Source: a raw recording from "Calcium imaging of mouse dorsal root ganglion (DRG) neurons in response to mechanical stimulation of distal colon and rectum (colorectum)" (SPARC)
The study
The authors image mouse dorsal root ganglia (DRG, T12 to S1) kept ex vivo and still connected to the colorectum, to characterise how colorectal sensory neurons respond to mechanical and chemical stimuli and to map where those neurons lie.

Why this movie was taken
It is one of many routine recordings, not chosen for what it shows, and may be uneventful. It films an L5 ganglion from a zymosan-group mouse (sex and age not given). VGLUT2 sensory neurons express GCaMP6f, brighter when calcium rises. The stimulus, inferred from the file name, is probably graded colorectal distension (15 to 60 mmHg); onset times are not recorded. Only a small share of a ganglion's neurons serve the colon. Left: widefield fluorescence, reduced in size. Right: the same field, aligned, showing local rise over baseline relative to surroundings (black none, white 6%), lightly smoothed; it hides field-wide changes, and movement, focus shifts or debris can light it up. Rings or crescents during shifts are probably dust. One frame in 7 of 1225 was kept (175), so brief events may be missed. No time stamps or scale; complete recordings in this series last about 30 to 35 s.

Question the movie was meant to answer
Do any neurons in this ganglion change their calcium signal during the recording, and if so where and when?

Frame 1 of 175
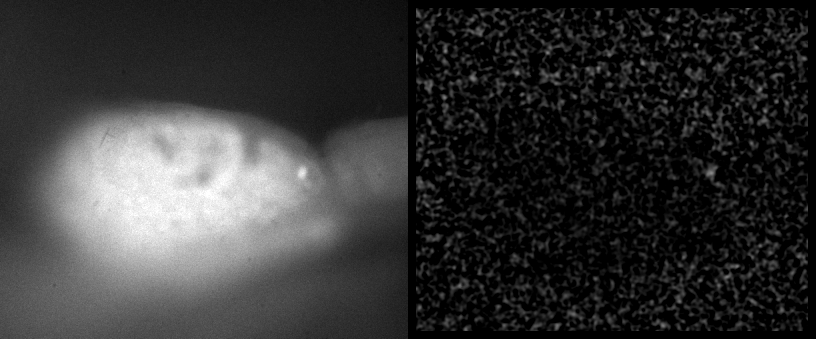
This L5 dorsal root ganglion packs the cell bodies of sensory neurons, each with one axon branch running to peripheral tissue and another to the spinal cord. VGLUT2 marks glutamatergic neurons, a large share of DRG afferents, so the GCaMP6f glow comes from many overlapping somata and out-of-focus cells, which is probably why the ganglion looks like a nearly continuous bright mass. In colorectal afferents, stretch of the gut wall opens mechanosensitive channels at the endings. Spikes then travel to the ganglion, where they can invade the soma, open voltage-gated calcium channels and brighten GCaMP6f. Distension, if that is the stimulus here, would test which few L5 somata receive such spikes; zymosan is used in other work to sensitise colorectal afferents.

For now most of the ganglion is quiet, with only grainy noise in the change map. One compact, soma-sized spot near the tapered end is already much brighter than its neighbours, and the map shows a faint rise of a few percent at the same place. This neuron may hold slightly raised calcium at the start, from spontaneous firing or an earlier response. Its high resting brightness alone could equally reflect strong GCaMP expression or poor health, and one frame cannot separate these.

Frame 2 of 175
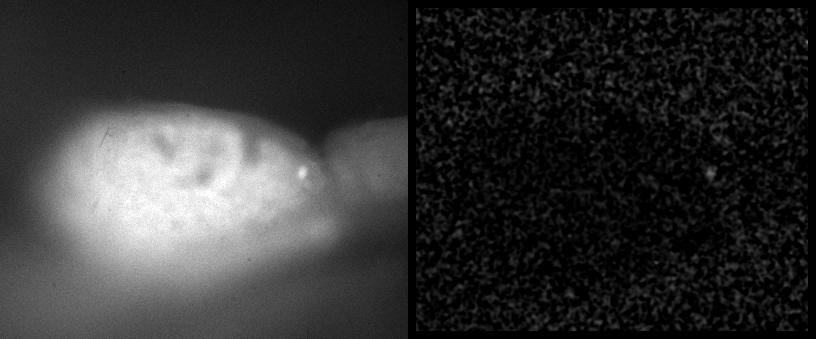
The ganglion stays quiet over this interval, probably about 0.2 s if this recording runs as long as others in its series. No further soma rises above the noise, so there is no sign yet of a stimulus-driven volley reaching L5.

The bright neuron near the tapered end keeps its faint rise of a few percent, in the same place and at about the same level, while the grain around it dims and rearranges. That persistence makes chance noise an unlikely explanation, but it does not yet show a new response. Somatic calcium is cleared slowly enough, and GCaMP6f reports it with enough lag, that a signal left from earlier spikes would barely change in so short a time. The cell could be emptying calcium after firing or holding it up with ongoing spikes; a slight focus offset on such a bright cell could also mimic a small rise. A steady fall over the coming seconds would favour recovery or bleaching over continued firing.

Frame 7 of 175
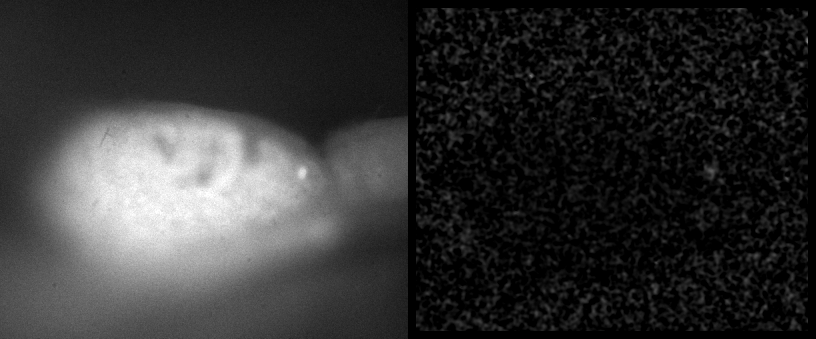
The ganglion remains quiet over roughly the next second, and no additional neuron shows a calcium rise, so nothing yet looks like colonic afferents being recruited.

The bright neuron near the tapered end seems to lose part of its small excess. Its spot in the change map is compact at first, then weaker and patchier, ending only slightly above the surrounding grain, while the soma itself stays bright in the raw view. A decline over about a second would fit pumps and mitochondria clearing calcium left from earlier spikes, with GCaMP6f dimming as calcium unbinds. This weakens the idea of firing strong enough to hold calcium up, but the drop is close to the noise, and bleaching or a slight focus drift could also produce it. Most of this cell's brightness does not fall with the small signal, so it probably reflects high GCaMP expression or chronically raised calcium rather than one fading response.

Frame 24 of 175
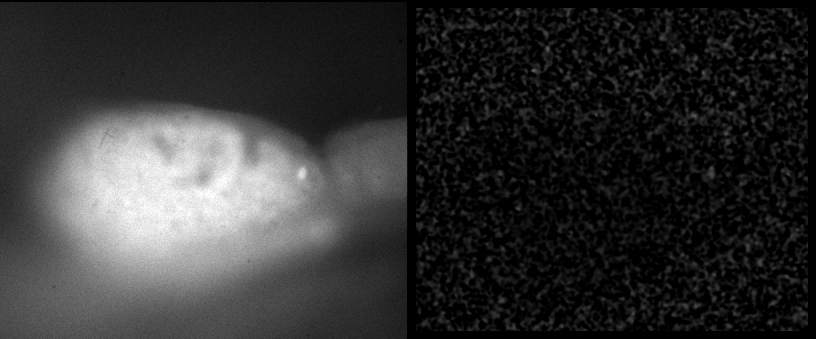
The ganglion is displaced slightly early in this interval and stays displaced for the rest of it, roughly three seconds in all, yet no second soma rises above the grain. The shift is less than a tenth of the bright neuron's width, too small to add much false signal. Distension could tug the ganglion through its nerve, but bath flow or drift could do the same. Silence would be unsurprising even under distension: in a similar preparation only 7 of 791 responding colorectal neurons lay in L5, all needing noxious pressure [PMC6513768]. A single spike there raised GCaMP6f fluorescence by more than 3%, which would be marginal here and could fall between sampled moments.

The bright neuron near the tapered end keeps an excess of a little over 1% at every sampled moment, flickering in shape but not clearly declining, and with no upstroke when the ganglion moves. A simple GCaMP6f transient after a short burst would usually fade more than this over several seconds. Slow calcium clearance after heavier activity, low-rate firing, or bleaching and slight focus drift in a strongly labelled cell therefore seem likelier. With no distinct upstroke, this is not evidence of a stimulus response.

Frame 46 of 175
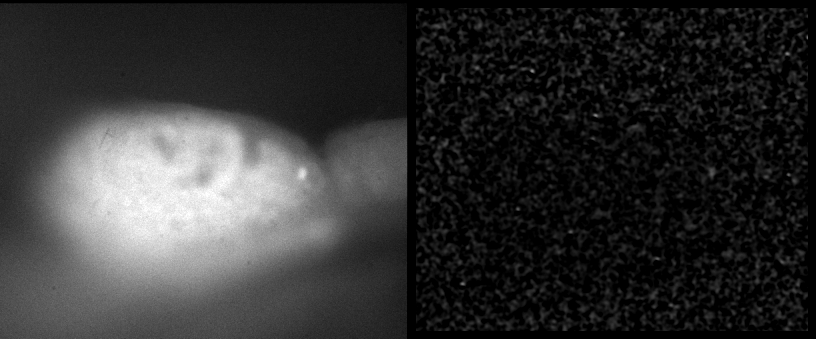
The ganglion still recruits no neuron over roughly another four seconds; no soma brightens and holds its signal. What does change is mechanical. The ganglion returns from its small displacement about midway, after four to five seconds, then about a second and a half later jumps again, more than twice as far, to about a fifth of the bright neuron's width. Specks then appear in the change map, some beyond the tissue edge, with a faint arc beside the dark surface markings. Dust and tissue edges displaced by the shift explain these better than calcium. An abrupt, larger second shift would suit a higher distension pressure tugging the nerve, but movement alone does not identify its source.

The bright neuron near the tapered end keeps its excess of about 1% throughout. It dips briefly around the return and again just after the second shift, but stays above comparable spots on the ganglion and never exceeds its earlier level. It gives no rise at the onset of the shift, so low-rate firing, slow calcium clearance, bleaching and small focus changes all remain possible, and nothing marks a new response.

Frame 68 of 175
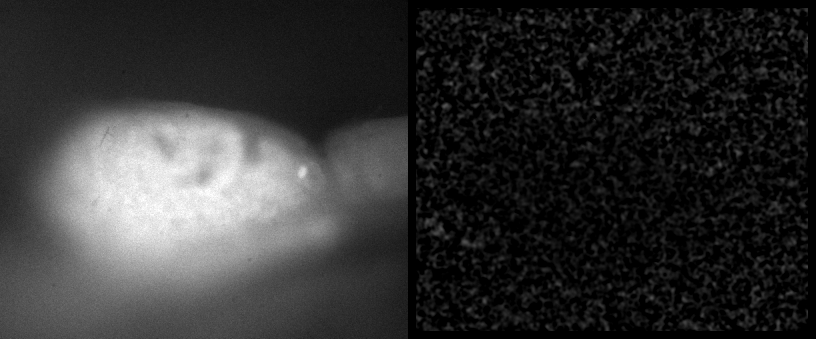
The ganglion recruits no neuron over roughly another four seconds. It stays displaced for most of this time, creeping to about a quarter of the bright neuron's width, then moves back within about half a second near the end. Specks keep the same places and vanish together on its return, whereas neurons emptying calcium would fade individually, so dust is the likelier source. This displacement and the smaller one before it each lasted four to five seconds, close to the 5-second pressure steps used in a similar preparation [PMC6513768], and ganglia in other distension recordings of this series shift in the same way. Distension pulling on the nerve is therefore the likeliest cause, though no pressure record confirms it. If so, neither step drives detectable calcium entry in the L5 cell bodies in focus.

The bright neuron near the tapered end holds an excess of about 1% for the first second, then weakens and shows it only intermittently, while its soma stays bright in the raw view. This makes sustained firing less likely and fits slow calcium clearance, bleaching or a small focus change.

A faint patch travels along the blurred blunt end late in the interval. A cell body cannot travel like this, so drifting debris is likelier than a response.

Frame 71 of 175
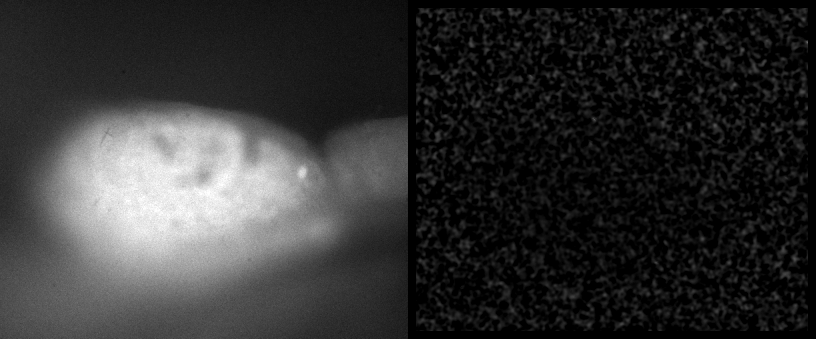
The ganglion settles at its earlier position and stays at rest for roughly another half second: no soma rises above the grain, so no calcium entry strong enough to detect follows the displacement in the L5 cell bodies in focus. The bright neuron near the tapered end loses its last weak excess into the grain while its soma remains bright. Most of that brightness is therefore a standing property of the cell, such as high GCaMP expression or chronically raised calcium, rather than current firing.

The faint patch at the blunt end breaks up into the grain instead of settling on one soma, which further weakens the case for a response there. Movement is no longer adding false signals. Colonic afferents could still have fired too sparsely to see, or have their somata out of focus, so silence after a probable distension step does not show that the step failed to excite the gut's afferents.

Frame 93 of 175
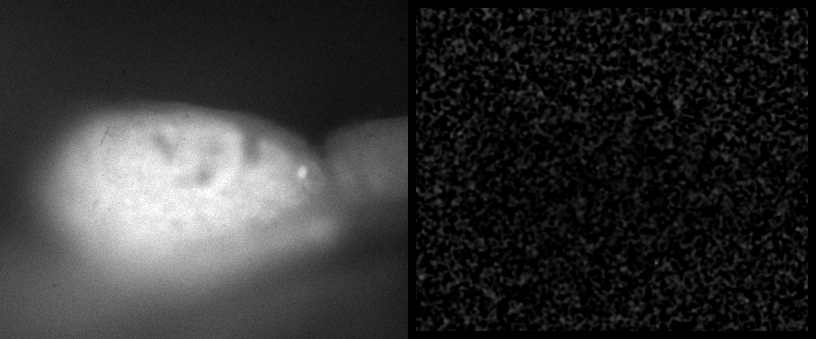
The ganglion stays at rest for roughly another four seconds, which takes the recording past its midpoint without any recruited neuron. It is also mechanically still, so nothing suggests a pull from the gut now. Faint flecks come and go in the change map, but none returns to the same soma at successive moments, and some lie beyond the tissue, where there are no cell bodies to respond. Sustained firing of the kind that slowly adapting, stretch-sensitive colorectal afferents can give during a held distension should build up somatic calcium over seconds, so the sampled moments argue against a strong, lasting response in the L5 somata in focus. A few isolated spikes, or a brief transient between samples, could still have been missed.

The bright neuron near the tapered end shows a barely detectable excess now and then in the first half of the interval, well under 1%, and none by the end. Its soma remains bright but is slowly dimming, by more than the tissue around it. This gradual fade without fresh rises fits bleaching, a slow loss of focus or calcium falling over many seconds, on top of a high standing brightness.

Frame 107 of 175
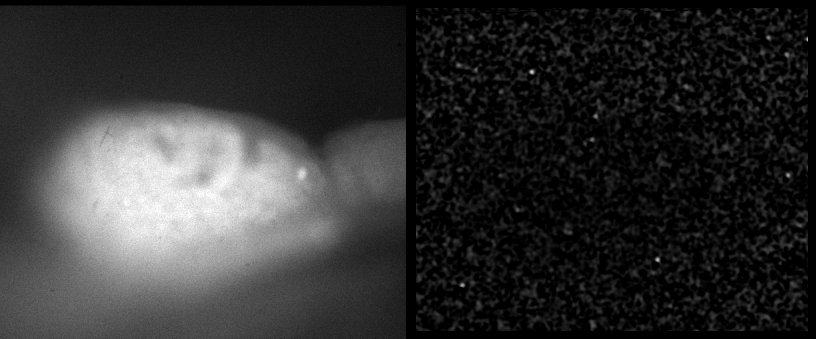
The ganglion stays at rest for most of another two to three seconds, then jumps at the very end, within about 0.2 s, by nearly half the bright neuron's width, still without recruiting a neuron. Several pinpoint flashes appear together in the change map just as the field shifts. They are smaller than a soma, and most lie beyond the ganglion, several next to dark specks of dust, so dust displaced relative to the realigned tissue explains them better than calcium entry. The few over the ganglion share that timing and size and do not mark responding cells.

This is the third such shift and the largest: each has been bigger than the one before. Growing, abrupt shifts are what rising steps of distension would give if the gut tugs the ganglion through its nerve, and other distension recordings of this series move similarly. Bath flow or stage movement would be less likely to grow in steps, but is not excluded. If this is a distension step, any somatic calcium rise might still follow. The bright neuron near the tapered end shows no excess before or at the shift, so it gives no sign of responding to the pull.

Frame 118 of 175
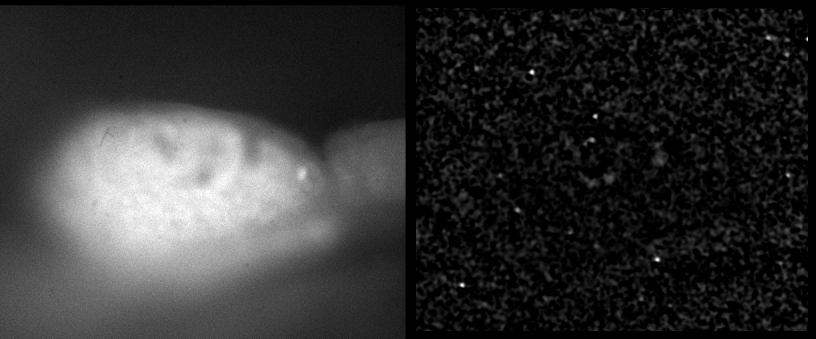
The ganglion stays displaced for roughly another two seconds, holding its new position with little further sideways movement, while no neuron gives a convincing calcium rise. The pinpoint signals persist at the same places throughout, as expected of dust offset from the realigned tissue for as long as the displacement lasts.

Within the first second, faint soma-sized patches begin to build up over the ganglion, reaching about 1 to 2% by the end. A gradual rise of this kind could be somatic calcium accumulating during firing. However, the patches lie at the dark surface markings, change outline from moment to moment, and resemble the arc that appeared there during the earlier shift. The markings also stand out less than before the shift, as if tilted or slightly defocused. Tissue glow spreading over blurred markings is therefore the likelier cause. Patches that outlast the return of the ganglion to its place would favour calcium.

The bright neuron near the tapered end shows no excess. The pull probably comes from a distended gut, but nothing recorded here confirms it.

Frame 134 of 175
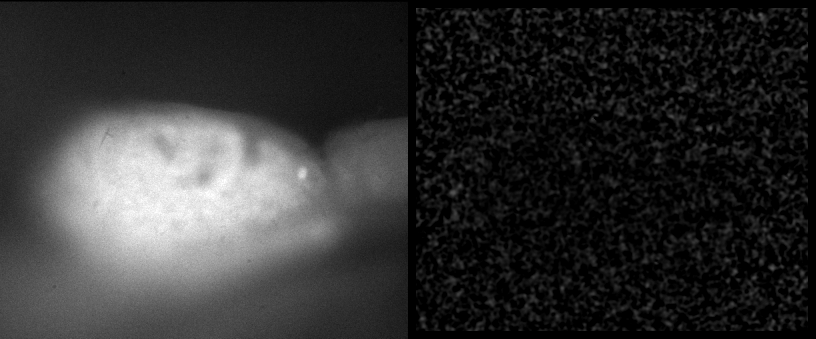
The ganglion settles back close to its earlier position near the end of roughly another three seconds, still without recruiting a neuron. It was held displaced for about five seconds and then returned over a little more than half a second. The soma-sized patches beside the dark surface markings persist while it is displaced, then disappear into the grain together with the dust specks. This goes against calcium, since the patches do not clearly outlast the displacement. Speed alone would not settle it, because GCaMP6f in a similar preparation is fast enough to resolve single spikes at up to 4 Hz [PMC6513768]; the stronger evidence is that they fade in step with dust that cannot fire. Tissue blurred or refocused around the markings explains this better, though a small calcium rise beneath it cannot be excluded.

The bright neuron near the tapered end stays bright with no excess. Three abrupt displacements of increasing size, each lasting four to five seconds, fit graded distension steps pulling the nerve better than random drift. No detectable calcium response follows so far.

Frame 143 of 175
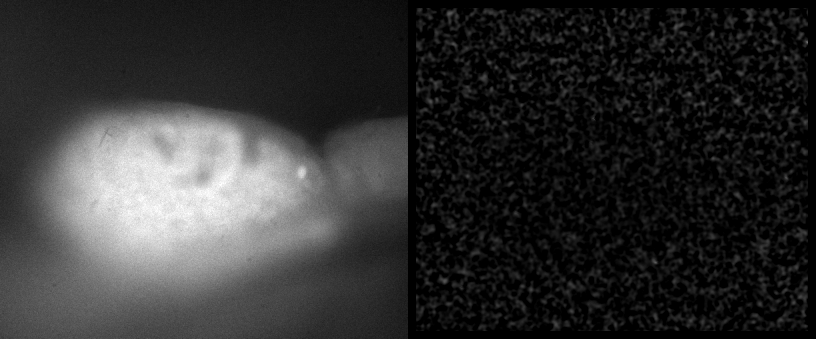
The ganglion stays at rest for most of another two seconds, and no L5 soma gives a calcium rise that stands out from the grain and lasts. It no longer jumps, but relaxes slowly sideways by about a twentieth of the bright neuron's width, as tissue might after being pulled and released. Colorectal afferents that fired strongly up to the end of the displacement could still be clearing calcium at the start of this interval, and GCaMP6f would show them fading one by one. None does, which further supports reading the earlier patches as an effect of movement and focus, although a weak or quickly cleared response remains possible.

The only hint of structure is a faint, thin streak at the edge of the dark surface marking nearest the tapered end, which is barely above the grain and gone by the end. A firing cell body would brighten as a rounded patch, so that edge, not yet quite back in place or focus, is likelier. The bright neuron near the tapered end again shows no excess.

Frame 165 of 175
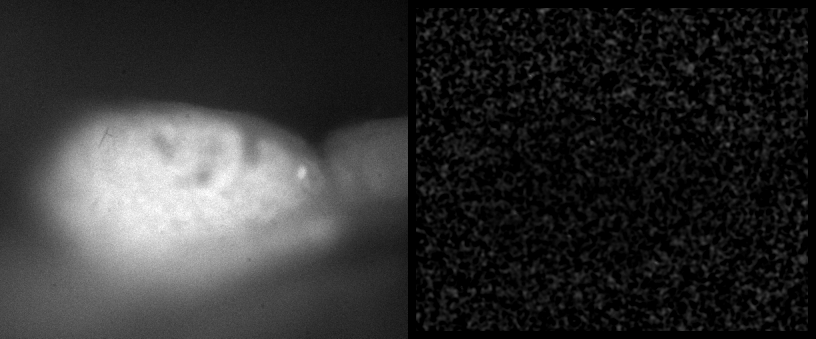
The ganglion stays at rest for roughly another four seconds, and no L5 soma shows a calcium rise. It also holds its position, so movement is neither adding false signals nor offering a new hint of a pull from the gut. The faintly brighter clumps late in the interval change place between sampled moments and lie beyond the ganglion's edge, so they are noise rather than responding cells.

The silence is fairly informative, because the grain is weakest over the ganglion itself: a sharply focused neuron that fired strongly for a second or more should have stood out. It does not exclude weaker activity, since glow from overlapping and deeper somata dilutes each cell's fractional rise, and a few spikes in a buried colorectal neuron could be lost in it. The bright neuron near the tapered end stays bright with no excess, again fitting a steady property of that cell rather than ongoing changes in firing.

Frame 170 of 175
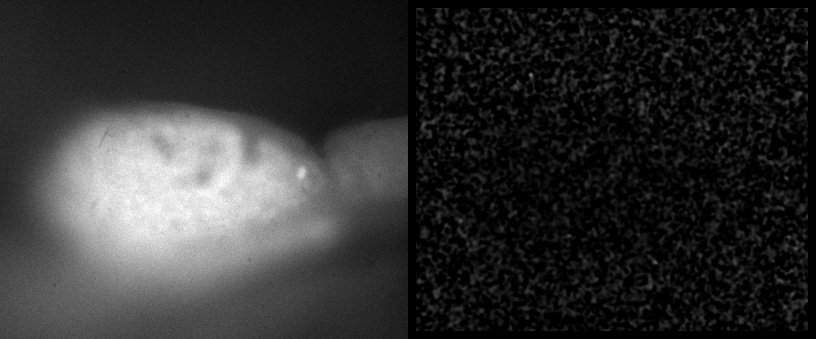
The ganglion stays at rest for most of another second: no L5 soma brightens, and the bright neuron near the tapered end again gives no excess. With the recording nearly over, a strong, late-building response in the neurons in focus has still not appeared.

What may be starting is another small mechanical shift. In the second half of the interval a few pinpoint signals appear and hold their places, one of them close to a dark dust speck in the dark area beyond the ganglion and another over the adjoining tissue. They are much smaller than a cell body, and they resemble the dust signals of the earlier displacements, so slight movement explains them better than calcium entry. The ganglion itself moves too little for this to be certain. A tug through the nerve from the gut is possible, but drift or bath flow would look the same, and no calcium rise accompanies it.

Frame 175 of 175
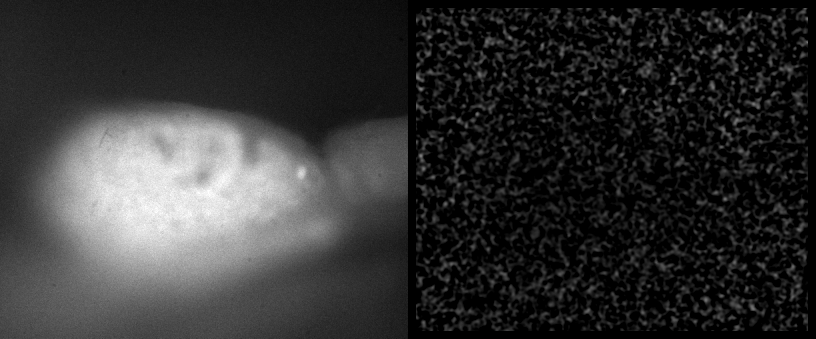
The ganglion ends the recording at rest: over roughly the last second no L5 soma brightens, and the bright neuron near the tapered end still gives no excess. The grain strengthens at the very last moment, but it does so across the whole field, including the dark area without cell bodies. That points to noise, probably from less smoothing at the end of the recording, rather than calcium entry. The small shift that began just before remains, at about a twentieth of the bright neuron's width, but does not grow into a displacement like the earlier ones.

Overall, no neuron in focus gives a convincing calcium response. The one candidate, that bright neuron's weak early excess, had no upstroke and faded slowly through the first half without following any of the three displacements. If these were distension steps, their afferents here may have been too few, too deep or too sparsely active to detect; in a similar preparation under 1% of responding colorectal neurons lay in L5 [PMC6513768]. The silence therefore cannot show that L5 lacks colonic input, or whether zymosan changed its sensitivity.

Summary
Colorectal sensory neurons have their cell bodies in dorsal root ganglia. Stretch of the gut makes their endings fire, and spikes reaching the soma can admit calcium and brighten GCaMP6f. Here the L5 ganglion showed no recruited neuron in the whole recording (times assume 30 to 35 s in total). One bright neuron near the tapered end began with an excess of about 2%, held a little over 1% until about 8 s (frame 40), then faded intermittently and was lost by about 15 to 18 s (frames 83 to 90). It had no upstroke. The soma stayed bright but dimmed by about 8% overall, against about 4% in the tissue around it.

The ganglion was displaced three times, each time further: frames 10 to 33, 41 to 67 and 107 to 133, or about 4 to 5 s each. The shifts were roughly a tenth, a quarter and a half of the bright neuron's width. Specks and patches appeared with the second and third and disappeared on return, as expected of dust and refocused tissue rather than calcium. The abrupt, growing steps probably mark graded distension pulling the nerve: a similar preparation uses 5-second pressure steps [PMC6513768], and other distension recordings of this series shift in the same way. No pressure record confirms it.

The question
No neuron in focus shows a convincing stimulus-like calcium rise. The only candidate is the bright neuron near the tapered end, whose weak excess is present in frames 1 and 46, intermittent around frame 68 and absent from about frame 90. It did not rise at any displacement, so recovery from earlier firing, bleaching or a slow focus change is likelier than a response. The patches around frames 110 to 133 followed the displacement and lay at markings that lost contrast, so they are probably not responses.

The movie answers the question partly. It argues against strong, lasting activity in sharply focused neurons, and a lasting response was recognisable in another distension recording, where one L2 soma brightened during a step and stayed bright after the ganglion returned. Single-spike transients of about 3% could be missed here, as could deep or field-wide changes. Silence is not surprising, since only 7 of 791 responding colorectal neurons lay in L5 in that similar preparation, all high-threshold [PMC6513768].

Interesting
1. One neuron is persistently much brighter than its neighbours and fades about twice as much as the tissue around it. It may express more GCaMP and bleach visibly above the haze, or hold chronically high calcium that falls through the recording. I am confident of the brightness and the fade, not the cause. A calcium-insensitive co-label, a viability dye and a brief potassium depolarisation would separate these: a healthy, high-expressing cell should still respond.

2. The ganglion moved in three growing steps. The first two began about 6 s apart and the third about twice that interval later, as if one step between them left the ganglion in place. I am sure of the movement and fairly confident that distension caused it, but not why one step should be missing. Recording colonic pressure alongside, and slackening the nerve, would test this. Spontaneous contraction is less likely if the bath contained nifedipine, as in the similar preparation [PMC6513768].

3. Dark markings on the ganglion surface could be blood vessels, pigment cells or debris, and they hide neurons beneath. Their identity is a guess. A vessel stain with brightfield imaging would identify them, and optical sectioning could test for calcium rises in nearby somata during movement.

